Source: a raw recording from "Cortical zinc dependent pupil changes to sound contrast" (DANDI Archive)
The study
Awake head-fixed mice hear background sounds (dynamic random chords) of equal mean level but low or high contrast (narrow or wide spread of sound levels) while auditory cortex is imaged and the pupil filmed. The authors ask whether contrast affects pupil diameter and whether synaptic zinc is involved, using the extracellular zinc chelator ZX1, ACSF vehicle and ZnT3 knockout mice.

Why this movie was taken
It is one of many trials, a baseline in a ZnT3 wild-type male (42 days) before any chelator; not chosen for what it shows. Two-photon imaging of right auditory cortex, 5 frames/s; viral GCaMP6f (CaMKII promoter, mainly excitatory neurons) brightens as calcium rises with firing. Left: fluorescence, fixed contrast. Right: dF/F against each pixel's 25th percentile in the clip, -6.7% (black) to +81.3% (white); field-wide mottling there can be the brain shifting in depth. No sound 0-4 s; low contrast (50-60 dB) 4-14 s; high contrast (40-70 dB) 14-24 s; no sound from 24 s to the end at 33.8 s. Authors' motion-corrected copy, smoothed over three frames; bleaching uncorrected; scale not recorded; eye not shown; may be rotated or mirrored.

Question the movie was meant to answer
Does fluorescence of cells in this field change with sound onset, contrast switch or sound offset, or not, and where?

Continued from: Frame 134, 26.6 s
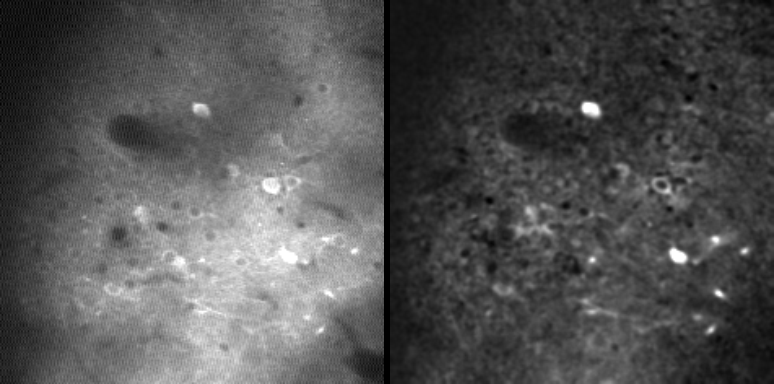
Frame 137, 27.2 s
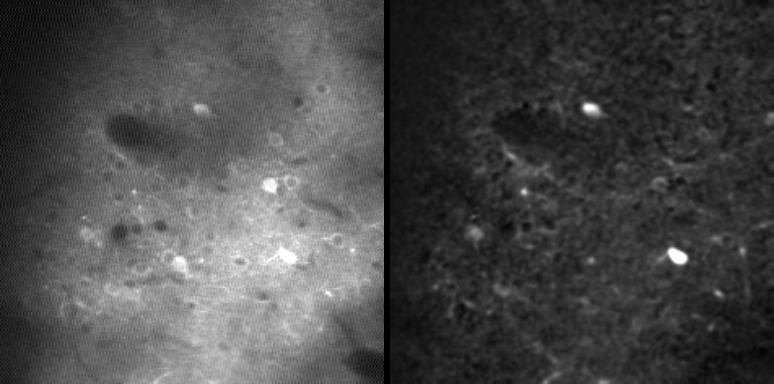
The cortex shifts back in depth as the burst near the field's edge winds down, so most signals lost here mix calcium decay with defocus. The branched dF/F patch disappears by 27.0 s as the smaller vessels regain three separate gaps, which supports reading it as displaced tissue. The isolated ring sharpens again, while the ring beside the brightest soma loses its dF/F.

The edge puncta fade steadily together, yet the soma nearest them stays saturated. Its outer link is gone by 26.8 s and a short process appears on the opposite side, probably another dendrite of this cell entering the plane, since renewed firing should have refilled the first link too. The soma may be decaying behind the saturated scale.

The offset candidate dims in fluorescence and begins to shrink in dF/F, as if its calcium is finally falling. A punctum below the largest vessel, a rim streak and a branching neurite at the lower edge appear by 27.0 s, probably with the shift. The neuropil dims broadly, with no delayed network-wide response to offset.

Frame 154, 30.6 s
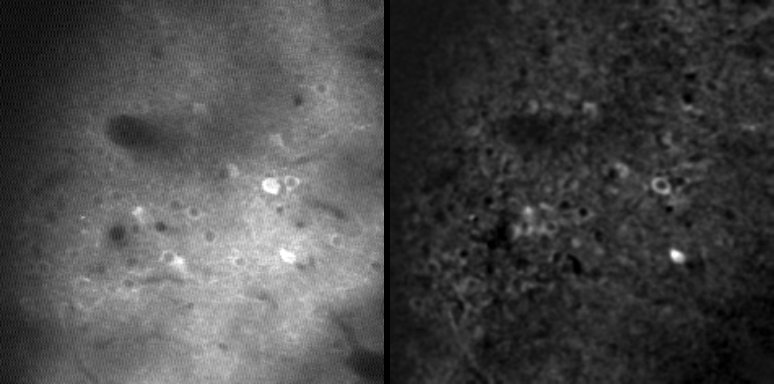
The excitatory network winds down in silence: the two strongest neurons lose calcium in the order they switched on after the sound, with no late rise across the field. The offset candidate beside the largest vessel falls fastest just before 27.6 s, pauses at about half its peak until 28.0 s, and then declines gradually; roughly a third of its peak remains at 29.4 s and little by 30.6 s. This is consistent with a burst that ended, perhaps with a few later spikes. The neuron between mid-field and the field's edge keeps its filled soma saturated until about 29 s, and by 30.6 s its saturated core is clearly smaller. Its slower fall points to continued firing. The nearby puncta are lost by 27.8 s. Fibres near that edge at 27.8 s and a short curved neurite at 28.4 s are brief, so they may be active or crossing the plane.

The cortex also settles gradually into a slightly different depth. Mottling deepens across the neuropil, rings sharpen around mid-field, and weak patches beside the smaller vessels strengthen from 28.4 s. The brightest soma gains dF/F mainly at its rim, as expected if the plane now cuts it more widely rather than if it fired.

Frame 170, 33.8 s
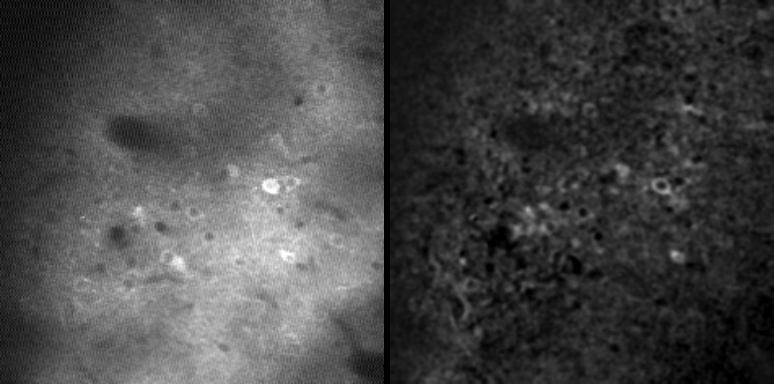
The last strongly active neuron, between mid-field and the field's edge, loses about half of its remaining calcium signal. Its soma rebounds slightly near 31.2 s, dims mainly between 31.6 and 32.8 s, and then levels off, dim but still about 30% dF/F above its surroundings at 33.8 s. The onset candidate beside the long-dendrite cell halved within about 0.7 s of its peak, so a decline stretched over several seconds, with a rebound in it, suggests continued firing rather than slow decay alone.

Brief activity continues elsewhere. A thin neurite near this soma and two lower-field puncta appear at 31.6 s and are gone by 32.2 s; several processes toward the edge flare by 32.8 s and vanish by 33.8 s. Rings and vessel gaps barely move, which favours spontaneous calcium over refocusing. The brightest soma's steady rim still fits a shifted plane.

Overall, this trial shows sparse candidates at onset and offset and one small, sustained step in a single neuron at the contrast switch; spontaneous bursts, changing arousal and movement prevent attributing any of them to sound.

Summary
Excitatory neurons in mouse auditory cortex fire sparsely, in bursts that load soma and dendrites with calcium, reported by GCaMP6f. In the opening silence, individual cells rose and fell on different schedules (0.2-3.8 s) over a broad neuropil swell, including one that filled a long, beaded neurite twice. Two neurons switched on around sound onset (4.0-4.2 s). Both they and the cells active before sound then faded, and the network stayed nearly quiet through most of the low-contrast sound. At the 14 s switch one dim soma below the smaller vessels, active since 12.2 s, nearly doubled its signal and kept it. From about 20.4 to 22.8 s the cortex moved, probably with the animal, as the pupil dilated, and displaced tissue produced much of the dF/F. The same soma was about twice as bright once this settled, so it probably fired. Around sound offset the lower neuropil rose (23.8-25.0 s) and a soma beside the largest vessel switched on (24.4-24.8 s). From 25.4 s a neuron that had been active in the opening silence fired again and stayed bright until about 32 s. By 33.8 s most calcium had fallen, and the plane still differed slightly from baseline.

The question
The movie answers this partly. Fluorescence rose near onset in two neurons, a ring-shaped soma beside the long-dendrite cell and another toward mid-field (4.0-4.2 s), while cells active before sound declined over the next seconds. In single trials from three other mice more elements rose together within 0.6 s of onset, so the onset change here is weak. After the contrast switch no widespread change followed; one neuron below the smaller vessels stepped from about 7 to 13% dF/F above its surroundings (13.8-14.2 s). Near offset, one soma beside the largest vessel, with no earlier burst, rose (24.2-24.8 s), and the lower-field neuropil climbed from just before offset to a peak near 25.0 s. Similar bursts occurred in silence, movement unsettled the offset baseline, and this is one trial. Timing therefore suggests candidates but cannot show that sound caused them or test zinc's role.

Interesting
1. The field was calmer during much of the sound (about 8-19.6 s) than in either silence. Sound might recruit inhibition that suppresses spontaneous bursts, but the recorded pupil shrank from 102 to 65% of its pre-sound mean over this time and widened to 92% around the movement, so arousal is at least as likely. Confidence is low. Compare many sound trials with equally long silent trials at matched pupil size, then image inhibitory neurons.

2. One neuron was active for several seconds in both silences (about 0.4-5 s and 25.6-32 s) and quiet under sound. This could be sustained firing, recurrent drive or sound-linked suppression. Four nearby puncta rose together at 25.4 s, as they had at 22.8 s without this soma, so they need not be its dendrites. I am fairly confident the soma's signal is calcium, because it stayed filled as focus changed, but unsure of the cause. Targeted patch recording during imaging would separate these.

3. Thin processes repeatedly faded before their somata (1.4 s, 5.0 s). Faster dendritic clearance could explain this, but depth shifts could too, so confidence is low to moderate. Fast volumetric imaging with a calcium-insensitive label would test it.

